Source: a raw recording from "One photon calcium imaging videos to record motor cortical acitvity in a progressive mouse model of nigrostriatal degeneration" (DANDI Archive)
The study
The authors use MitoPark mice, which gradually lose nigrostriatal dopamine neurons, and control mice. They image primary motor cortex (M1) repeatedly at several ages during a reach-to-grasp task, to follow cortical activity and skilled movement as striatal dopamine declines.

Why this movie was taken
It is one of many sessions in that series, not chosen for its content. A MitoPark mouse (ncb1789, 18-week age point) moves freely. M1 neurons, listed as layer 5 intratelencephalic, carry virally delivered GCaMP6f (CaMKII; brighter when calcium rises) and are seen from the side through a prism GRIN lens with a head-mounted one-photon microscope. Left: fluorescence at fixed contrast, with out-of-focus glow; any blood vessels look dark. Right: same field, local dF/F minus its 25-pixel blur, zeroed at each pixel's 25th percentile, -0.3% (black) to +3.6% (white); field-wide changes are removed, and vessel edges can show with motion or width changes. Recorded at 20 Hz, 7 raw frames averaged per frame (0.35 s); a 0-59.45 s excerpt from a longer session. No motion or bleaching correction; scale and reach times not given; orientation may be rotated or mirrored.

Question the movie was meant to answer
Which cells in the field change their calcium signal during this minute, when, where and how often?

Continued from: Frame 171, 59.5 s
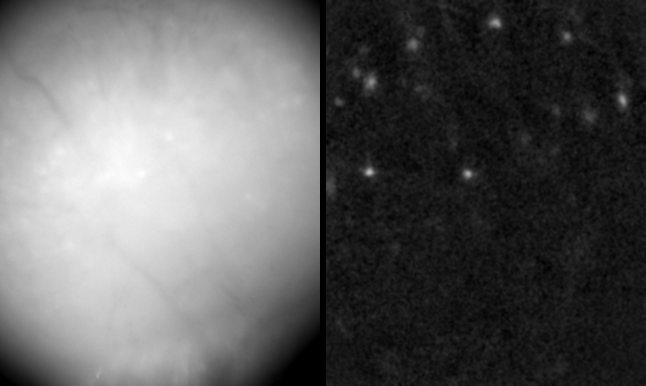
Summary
Layer 5 intratelencephalic neurons carry motor cortex output to other cortical areas and the striatum. When they spike, calcium enters and GCaMP6f brightens, then clears over about a second after a brief burst; bright events here halve in about 0.6-2.4 s. In this patch, local activity passes among individual neurons. A weaker field-wide signal, about -1 to +2%, rises and falls on top of this and is removed from the dF/F panel by design.

One edge neuron is very bright at the start, refires in bouts with a peak near 9.8 s, then fades. Recruitment broadens around 11.5 s, moves through a compact group at 16-18.5 s and nearly stops at 22.4 s. Wider, staggered recruitment follows at 24-30 s, with single cells dominating at 29.4, 31.8 and 32.5 s. After paired edge firing at 33.9 s, the patch is quietest near 36.4 s.

From 37 s activity rebuilds to its broadest point at 49-50 s. An extreme-edge neuron fires in repeated bouts, peaking near 43.4, 45.8 and 50.4 s, then declines smoothly. Edge neighbours fire in succession at 50-54 s, and by 59.5 s scattered edge, central, upper and far-side neurons are active.

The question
The movie answers this partly. By an approximate automatic count, about 114 sites give about 218 clear local events. Some 64 sites fire once, 24 twice and 26 three times or more, up to seven. Ninety-six of these sites lie in the active half, often along its edge; the other half holds 18, mostly toward the same edge. The frames at 0.0, 18.5, 33.9, 43.7 and 59.5 s show largely different active sets.

These counts depend on threshold: neighbours overlap, some sites may be dendrites, weak signals mix with motion and glow (28.7, 33.9 and 50.4 s), and the percentile baseline can hide steady firing. Display clipping hides repeated bouts in the brightest cells, although raw fluorescence recovers them. More active sites accompany a brighter whole field (correlation about 0.7), so wider co-activation is possible, but blood volume, illumination or motion could also change the glow; a control mouse shows a similar link and another session of this mouse does not. Without reach times, neither movement nor dopamine loss can be linked to these events.

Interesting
1. Edge neighbours repeatedly fire in succession (16-18.5 and 50-54 s), and three step up together at 46.2-46.9 s. Over the whole minute, however, only immediately adjoining sites correlate, which optical overlap can explain, and sites slightly farther apart do not. The spread in number of active sites is within what random time shifts give. Confidence is moderate for the successions and low for shared input. Motion-corrected source extraction over whole sessions, aligned to reaches, would test it.

2. The extreme-edge neuron stays elevated for more than 10 s through repeated peaks up to about 7%, then halves in about 1.9 s, at the slow end for this field. Calcium from successive bouts probably adds up, but residual spiking, slow clearance or heavy indicator buffering could slow the decline. Confidence is high for repeated peaks and low for the cause of the decay. Comparing decay times across cells, ages and control mice, with electrophysiology in similar cells, could separate these.

3. A compact central spot stays bright in raw fluorescence all minute, yet its local dF/F stays within about 1%, highest when the tissue shifts at 28.7 s. It could be an overfilled or unhealthy neuron, a tonically active one, or autofluorescence. Confidence is high for its persistence and low for its identity. Imaging at a calcium-insensitive wavelength and later histology for nuclear GCaMP filling would help.

